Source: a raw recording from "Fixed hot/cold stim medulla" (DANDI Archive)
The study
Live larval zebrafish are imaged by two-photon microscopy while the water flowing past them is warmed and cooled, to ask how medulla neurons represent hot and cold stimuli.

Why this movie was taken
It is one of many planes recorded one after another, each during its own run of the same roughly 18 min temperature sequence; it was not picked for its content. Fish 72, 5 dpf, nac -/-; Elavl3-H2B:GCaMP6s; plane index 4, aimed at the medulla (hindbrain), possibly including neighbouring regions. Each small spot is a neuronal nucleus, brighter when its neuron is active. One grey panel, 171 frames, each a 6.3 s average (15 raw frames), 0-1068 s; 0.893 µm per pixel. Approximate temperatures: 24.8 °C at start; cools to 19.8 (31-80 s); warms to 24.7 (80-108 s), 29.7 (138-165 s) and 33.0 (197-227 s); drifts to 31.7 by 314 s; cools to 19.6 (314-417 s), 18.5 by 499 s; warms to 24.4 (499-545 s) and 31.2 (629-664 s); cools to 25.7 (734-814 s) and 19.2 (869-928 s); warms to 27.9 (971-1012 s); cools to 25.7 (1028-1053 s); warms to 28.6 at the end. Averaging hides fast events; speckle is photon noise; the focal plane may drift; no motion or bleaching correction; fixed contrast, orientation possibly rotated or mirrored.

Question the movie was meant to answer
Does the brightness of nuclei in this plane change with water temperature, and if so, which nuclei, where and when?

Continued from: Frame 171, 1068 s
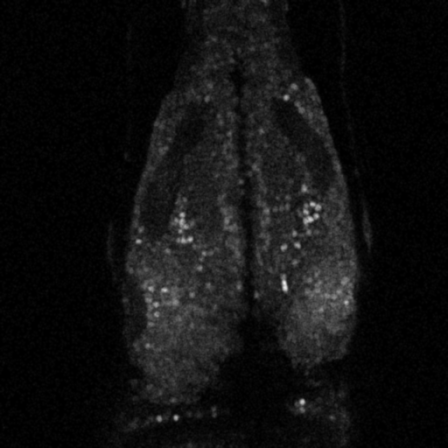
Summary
In larval zebrafish, sensory neurons detect water temperature and hindbrain circuits turn that input into signals that can shape swimming. Here cooling recruited hindbrain neurons on both sides four times: by 63 s, from about 346 to 415 s, weakly by 804 s, and strongly by 911 s. The rostral lateral lobes, possibly cerebellar, responded most repeatably, clearly from near 24-25 °C in the three large coolings. Spinal-side neurons were more variable: they joined near 21.5 °C first, at about 30-28 °C when cooling from heat, and only in lasting cold last. Rewarming silenced most cold-recruited cells over tens of seconds (80-101, 503-534 and 971-993 s), while the water was still cold. Heat evoked a different, brief pattern along the neuropil bands at 214 and 660 s, near 31 °C, which recurred at 308 and 710-735 s. Broad bursts at 138, 641, 773 and 1005 s each followed a smeared frame and probably accompanied movement. By 1068 s most neurons were quiet.

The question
Largely answered for populations: nuclear brightness changes with temperature. Rostral-lobe nuclei brighten on repeated cooling and dim on warming (strong at 415 and 911 s, fading at 515 s, diffuse at 144 s). The focal plane moves systematically as the water warms and cools, but at peak cold the lobes are still roughly 50-75% brighter than the neighbouring plane's warm tissue at matching depth. Medial and spinal-side nuclei also respond to cold, strongly at 415 and 967 s. Neighbours staying dim argues against the sensor's own temperature dependence. Heat recruits neuropil-bordering rows briefly above about 30 °C, and a group at the caudal end of one neuropil band for longer (239-339 and 710-779 s). The movie cannot cleanly separate level, rate, adaptation and swimming, and plane shifts prevent tracking many single nuclei.

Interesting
1. The lobes brighten below about 24-25 °C whatever the starting temperature, yet rewarming shuts them off at 20-21 °C (88, 515, 986 s), where they are strongly active during cooling. They may combine cold level with the direction of change. Moderate confidence; test equal steps from several starting temperatures at several rates, with motion correction.

2. Two kinds of burst occur. At 138, 635-641 and 1005 s scattered midline and medial nuclei follow a smeared frame, so movement fits. At 214 and 660 s mainly the same neuropil-bordering and medial rows switch on near 31 °C at nearly unchanged depth, and this fish's runs at two other planes show activation at the same times, so a heat trigger fits, perhaps through escape swimming. Moderate confidence; test with tail tracking, then in paralysed fish with motor-nerve recording.

3. Two lateral clusters behave differently. The elongated one is visible almost throughout; its partner, a ring around a dim centre (283, 804, 1068 s), vanishes after warming (170-182, 547-578, 660-685, 1012-1037 s) and returns as the plane drifts back. Both brighten further in cold. They could be paired, tonically active nuclei cut at different depths, or simply express more sensor. Low confidence; test with volumetric imaging at constant temperature, a second, activity-independent nuclear label, and atlas registration.

